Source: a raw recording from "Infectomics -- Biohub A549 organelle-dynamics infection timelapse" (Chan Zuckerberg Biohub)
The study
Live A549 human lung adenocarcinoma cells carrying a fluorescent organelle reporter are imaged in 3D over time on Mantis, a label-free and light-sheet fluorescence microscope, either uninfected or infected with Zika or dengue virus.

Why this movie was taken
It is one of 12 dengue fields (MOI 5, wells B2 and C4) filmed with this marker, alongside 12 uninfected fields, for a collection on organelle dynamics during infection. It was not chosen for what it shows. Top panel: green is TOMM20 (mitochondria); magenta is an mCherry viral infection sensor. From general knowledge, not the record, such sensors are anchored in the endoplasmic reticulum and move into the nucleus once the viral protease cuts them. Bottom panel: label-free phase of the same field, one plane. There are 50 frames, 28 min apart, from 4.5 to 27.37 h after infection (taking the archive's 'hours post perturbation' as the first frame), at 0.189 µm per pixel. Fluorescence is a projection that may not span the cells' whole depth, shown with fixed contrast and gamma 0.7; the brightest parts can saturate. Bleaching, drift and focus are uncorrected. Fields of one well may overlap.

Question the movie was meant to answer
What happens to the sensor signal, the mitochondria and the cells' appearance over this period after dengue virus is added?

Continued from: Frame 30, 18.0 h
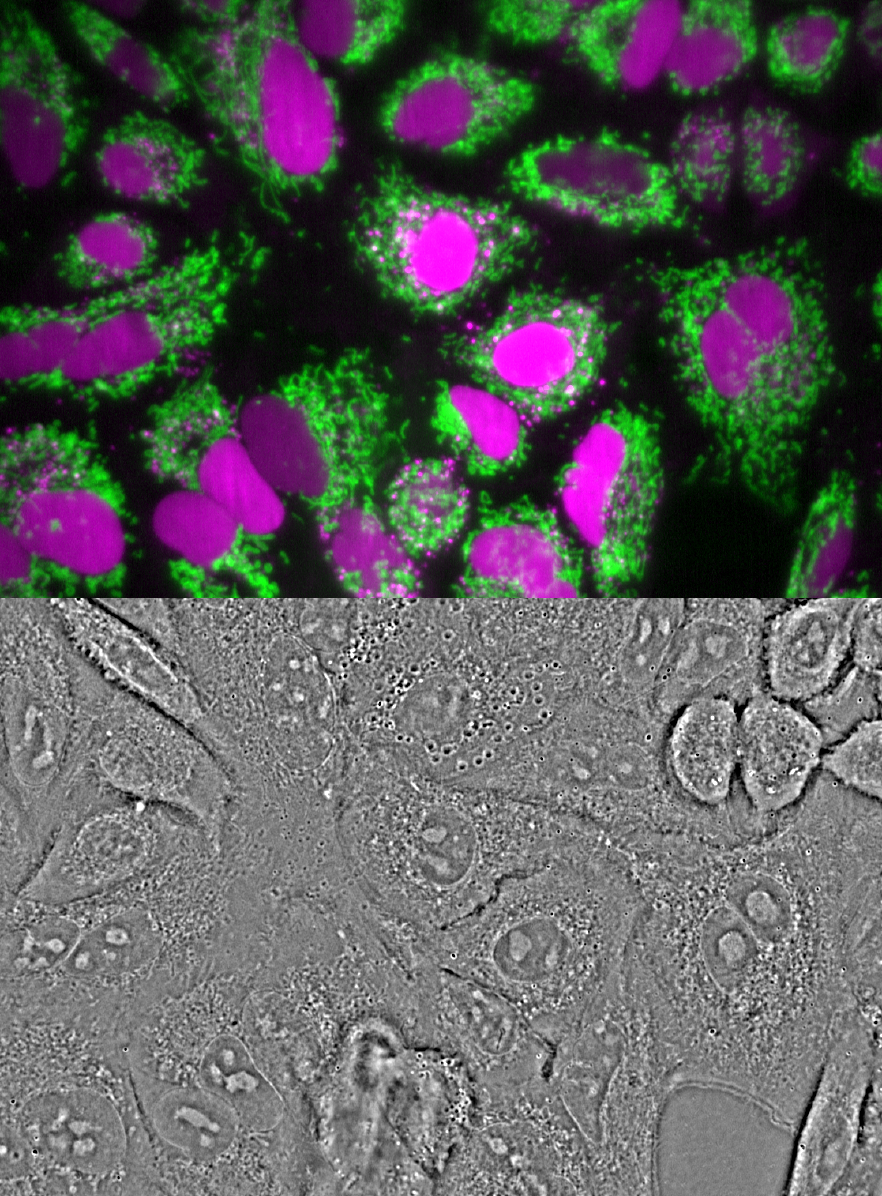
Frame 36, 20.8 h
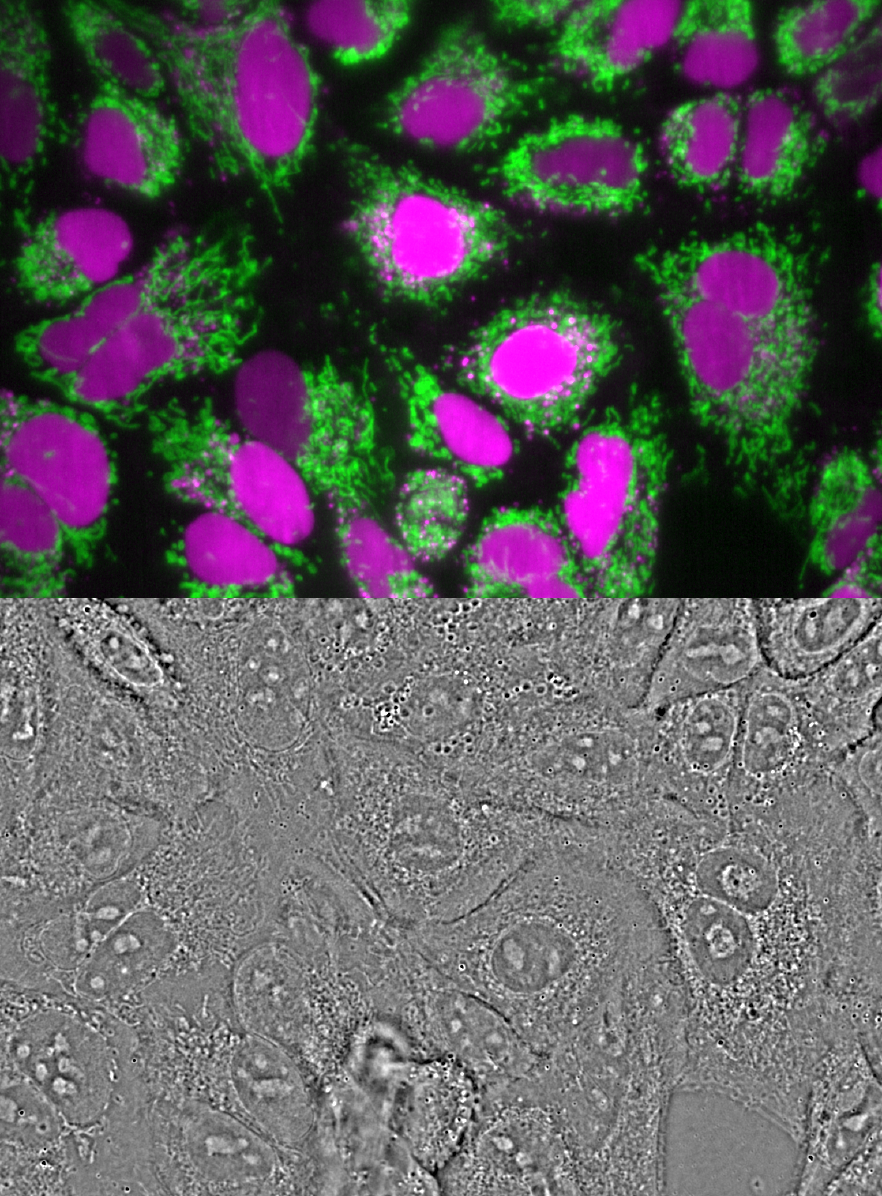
Nuclear import resumes in the upper-right daughters, supporting the view that their diffuse mCherry was already cleaved sensor awaiting re-formed envelopes. Their nuclei fill by about 18.5-19.0 h, as the cells flatten and nucleoli reappear, and their scattered mitochondria regroup into networks. The ring-shaped cell's daughters also gain nuclear mCherry early on, then hold it while their mitochondria gather on one side.

The oval cell's probable progeny, side by side since about 17-18 h, press their nuclei together beside one fan of long mitochondrial tubules. A sharp line separates the nuclei in phase and a mitochondrial thread comes to run along it. The binucleate cell shows a similar line between its two nuclei, so this does not settle whether cytokinesis was completed, failed or regressed.

The binucleate cell's nucleoli become ring-like in phase from about 19.9 h, while those of the oval progeny stay solid, so nucleolar stress fits better than a field-wide focus change, although local focus is not excluded. Its perinuclear cytoplasm, already granular at 18 h, coarsens only modestly. An uninfected binucleate cell of the same experiment becomes comparably granular, so this need not be viral. The sensor-rich daughters stay near saturation, so further cleavage there cannot be read. Neither field-wide mitochondrial fragmentation nor cell loss appears.

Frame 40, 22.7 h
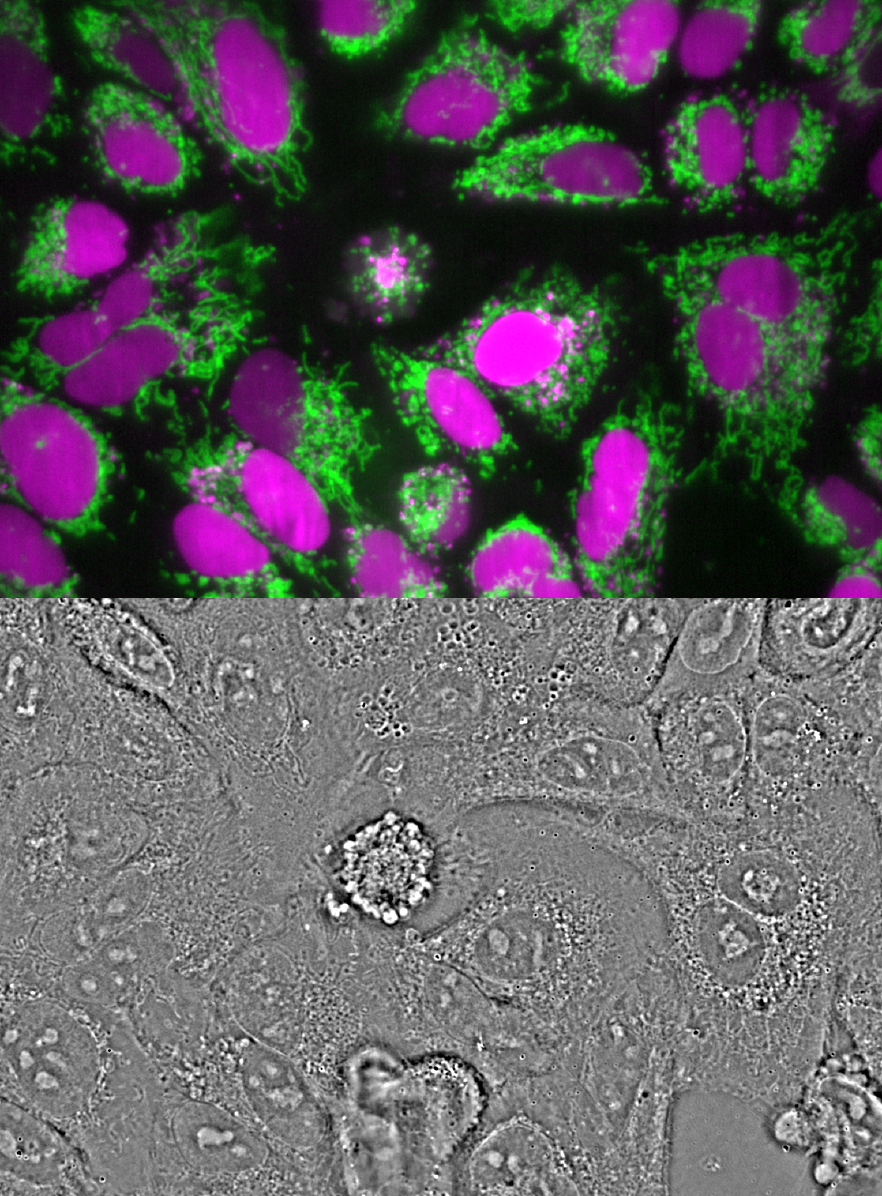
The upper sensor-rich daughter dies, the first convincing death in this field. At 21.8 h it is still flat with nucleoli; by 22.2 h it is a shrunken, heavily blebbed ball with shed fragments. Dense blebbing, persistent shrinkage and no daughters by 22.7 h fit apoptosis better than mitosis. Its large mCherry-filled nucleus is reduced to a small bright core with puncta, probably because freed mCherry leaks out while aggregate- or lysosome-held sensor stays, although part of the rounded cell may lie outside the projection. Its mitochondria collapse into dispersed pieces.

Its sister survives with a near-saturated nucleus and puncta gathering on one side. Both sisters already had shorter mitochondria than their neighbours, so stress may precede death; heavy viral load and sensor burden are both plausible causes. A second mCherry-positive cell, beside the gap at lower right, is blebbing by 22.7 h, its fate unclear.

The binucleate cell remains granular but attached. Elsewhere mitochondria stay tubular, so collapse accompanies individual deaths rather than protease activity in general.

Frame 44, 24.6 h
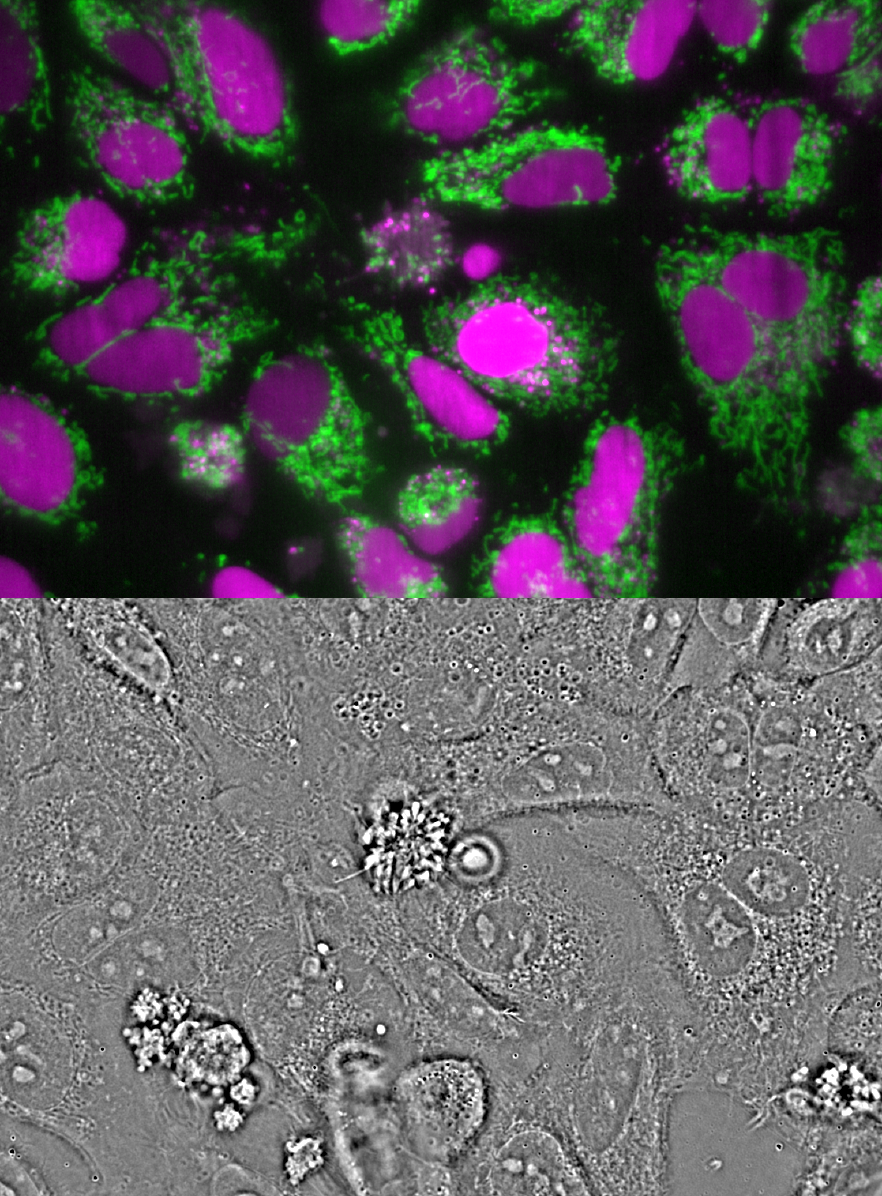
Death spreads to more cells with apparently active protease, reaching three in this field. The blebbing gap-side cell shrinks to a corpse with only faint mCherry, settling its fate. A puncta-rich lower-left cell follows. At 24.1 h it is retracting and rough-surfaced, its mitochondria short while mCherry still fills its nucleus; by 24.6 h it is a small ball ringed by shed bodies, and the nuclear signal is gone. Mitochondrial shortening and contraction thus precede the nuclear loss, as apoptosis would predict.

The dead sensor-rich daughter loses its bright core and most TOMM20 signal by 24.6 h. The smooth mCherry-filled sphere beside it is probably a membrane balloon or apoptotic body, perhaps part of secondary necrosis. Its sister survives, so strong nuclear mCherry does not fix the time of death.

The oval cell's probable progeny lose much of their fan of long tubules, leaving shorter pieces and some rings; stress or lamella retraction could explain this. The binucleate cell stays granular but attached with a tubular network.

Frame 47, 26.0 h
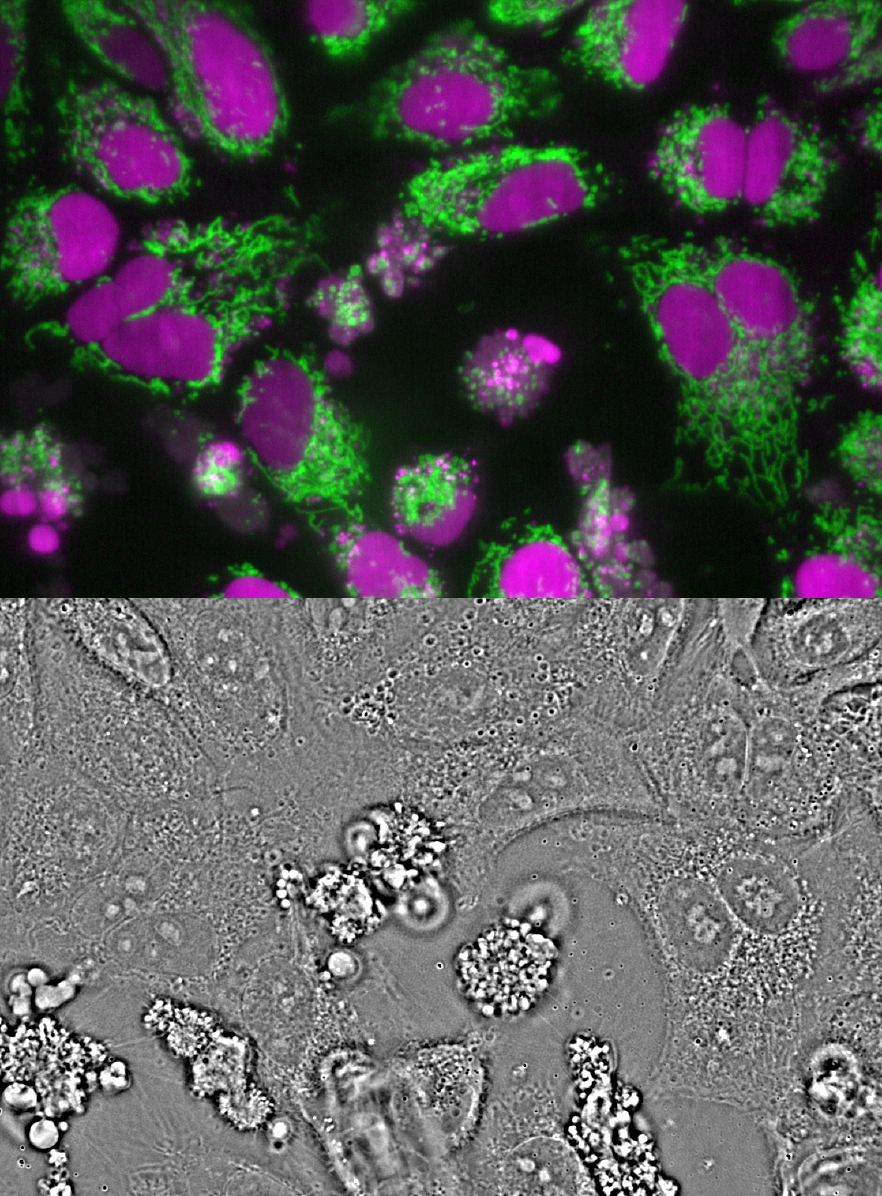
Death now accelerates: four more cells with strong nuclear mCherry collapse within an hour, bringing the field to seven. The surviving sensor-rich sister and the larger daughter of the gap-side cell that divided near 15 h are blebbed by 25.0 h; the other gap-side daughter, narrow and lying beside the sensor-rich sister, and the large left-edge cell follow by 25.5 h. Each goes from flat with an intact nucleus to a blebbing body within one frame, as in apoptotic execution. Freed mCherry leaves the nuclear outline and collects in bright spheres, either blebs or nuclear fragments, while mitochondria become scattered dots.

Both sister pairs have now died, the gap-side daughters within one frame of each other, while the paired daughters of the ring-shaped and upper-right cells all survive. Related cells may inherit a similar viral load, but they also share sensor level and neighbourhood. The dying cells include some of the brightest nuclei, whereas the dimmer binucleate, ring-mitochondria and oval-progeny cells persist. Heavier viral translation could explain this, but sensor level confounds it, and a bright cell at the lower edge still survives.

The oval progeny regain a fan of long tubules from 25.0 h, so their earlier loss was reversible rather than a prelude to death. The binucleate cell stays granular yet tubular.

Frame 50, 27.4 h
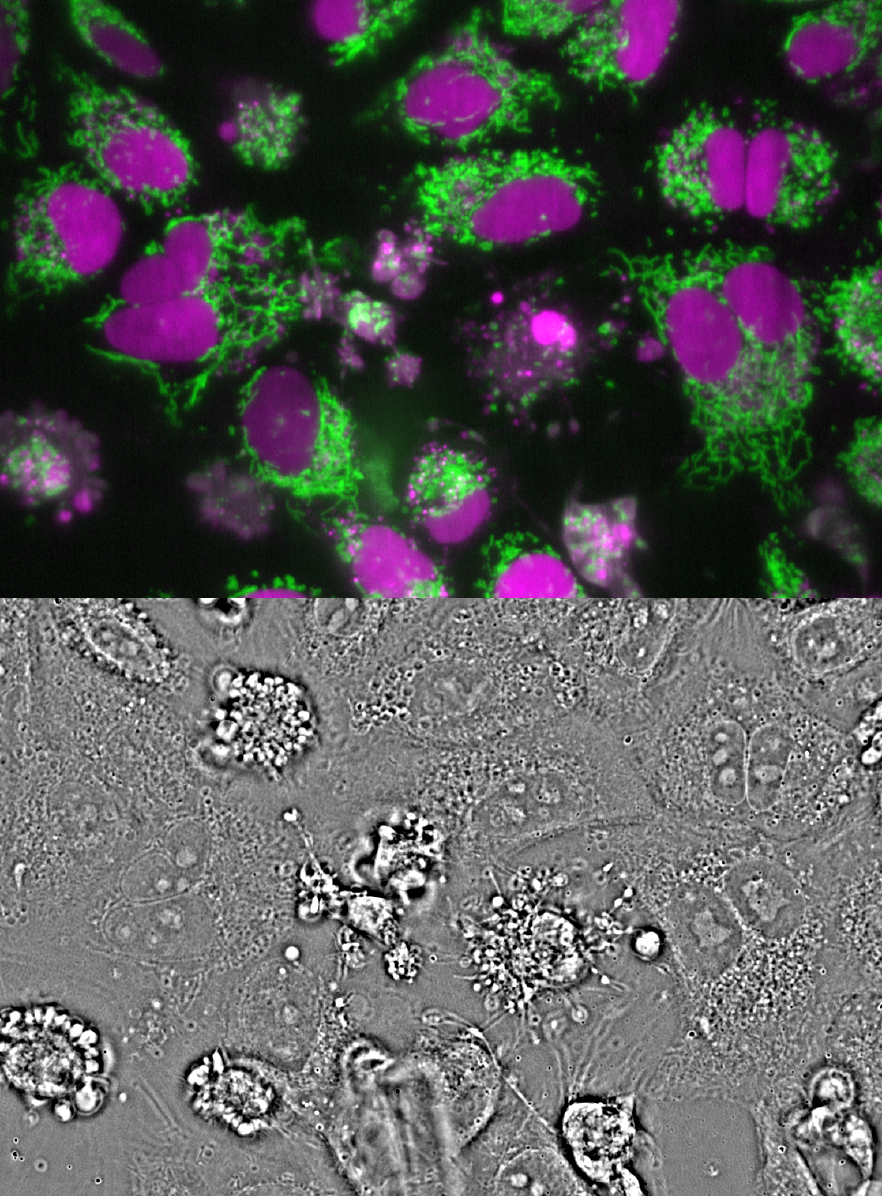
Death reaches an eighth protease-positive cell, the long cell, one of the first to fill its nucleus. It is still flat at 26.4 h, with a full nucleus and a trailing thread of mitochondria, but is a blebbing body by 26.9 h with its mCherry condensed to one side. By 27.4 h most mCherry is gone and TOMM20 is in dots, probably because membranes have been breached. A further small blebbed body appears at the upper edge by 26.9 h, probably another dying cell or a fragment. The bright cell at the lower-right edge also vanishes by 26.9 h, having either died or left the field.

Older corpses disassemble at different rates: the second sensor-rich daughter spreads into a fringed remnant with little TOMM20 and one bright mCherry core, suggesting secondary necrosis. The small cell with ring-like mitochondria now shows more dots, possibly an early warning.

The binucleate cell, oval progeny and bright lower-edge cell remain attached with filled nuclei. Across the movie, nuclear mCherry rises hours before death, while mitochondria stay largely tubular until collapse. Three uninfected fields of the same experiment show divisions but neither filled nuclei nor blebbing deaths over the same hours, so infection is the likeliest cause of both, though those fields come from one well and two are sparse.

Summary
Dengue RNA is translated at the ER, where NS2B-NS3 protease cuts the viral polyprotein and, if the sensor works as usual, frees mCherry to enter the nucleus. At 4.5 h most nuclei were darker than their cytoplasm. From about 8-10 h mCherry accumulated in a subset, including the sensor-rich cell before it divided, and by 15.7 h in most cells, though at different rates and from very different sensor levels. In other work a similar sensor also began to fill nuclei about 8 h after dengue infection (PMC9640912). Several cells divided between about 9 and 18 h, some already sensor-positive: freed mCherry dispersed in mitosis and refilled the daughters' nuclei, while mitochondria broke into short pieces and then regrouped. Non-dividing cells mostly kept tubular networks. The first convincing death came at 22.2 h, and at least eight sensor-positive cells had died by 26.9 h. Each collapsed from flat to blebbing within about one or two frames, lost nuclear mCherry and scattered its mitochondria, consistent with apoptosis and perhaps later secondary necrosis. Other positive cells, including the binucleate one, were still attached at 27.4 h.

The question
Largely answered. Sensor signal moves from cytoplasm and puncta into nuclei (compare 4.5, 11.0 and 15.7 h), fills nearly all visible nuclei by 22.7 h, and leaves them at death (22.7 and 27.4 h). Mitochondria show no general fragmentation or elongation before death; changes are mitotic (11.0 h), local or terminal. Reduced mitochondrial fusion reported in dengue-infected A549 cells (PMC4696832) could therefore be present without obvious shortening here. Cells stay flat until about 22 h, then some bleb and disintegrate. In three uninfected fields, nuclei stay darker than the sensor-bearing cytoplasm, even in sensor-rich cells and after division, and no cell blebs and dies. Sensor leak and general imaging damage are thus unlikely explanations, and a dengue field without the sensor also shows blebbing deaths from about 24 h, so the sensor is not required for death. Granular cytoplasm is less informative, because an uninfected binucleate cell shows it too. Limits: the uninfected fields come from one well and two are sparse, infection is inferred from the sensor, saturation hides late sensor increases, and projection limits mitochondrial measurements.

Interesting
1. Sensor-positive cells complete mitosis (gap-side cell, 14.8-15.7 h). Early infection may not block the cycle, and daughters could inherit viral machinery. The divisions are clear; infection is inferred. Test by tracking lineages, then staining NS3 and dsRNA and comparing division rates with uninfected fields.

2. Sisters share fates. Both sensor-rich daughters die (22.2 and 25.0 h) and both gap-side daughters die within one frame of each other (25.0 and 25.5 h), whereas the daughters of the ring-shaped, upper-right and oval cells all survive to 27.4 h. Viral load inherited from the mother may set the time of death. Low to moderate confidence, because sisters also share sensor level and neighbours, dying neighbours may release harmful signals, and only five pairs could be followed. Test with an independent viral RNA readout, a constitutive reference fluorophore, caspase reporters and caspase inhibition, comparing sisters with unrelated neighbours.

3. The oval cell's probable progeny lie side by side from about 17-18 h and stay paired to 27.4 h. A line and a mitochondrial thread separate their nuclei, but the binucleate cell shows a similar line, so failed or regressed cytokinesis, fusion and close apposition all remain possible. Low confidence. Test with membrane and midbody markers in 3D, and count binucleation in infected and uninfected wells.

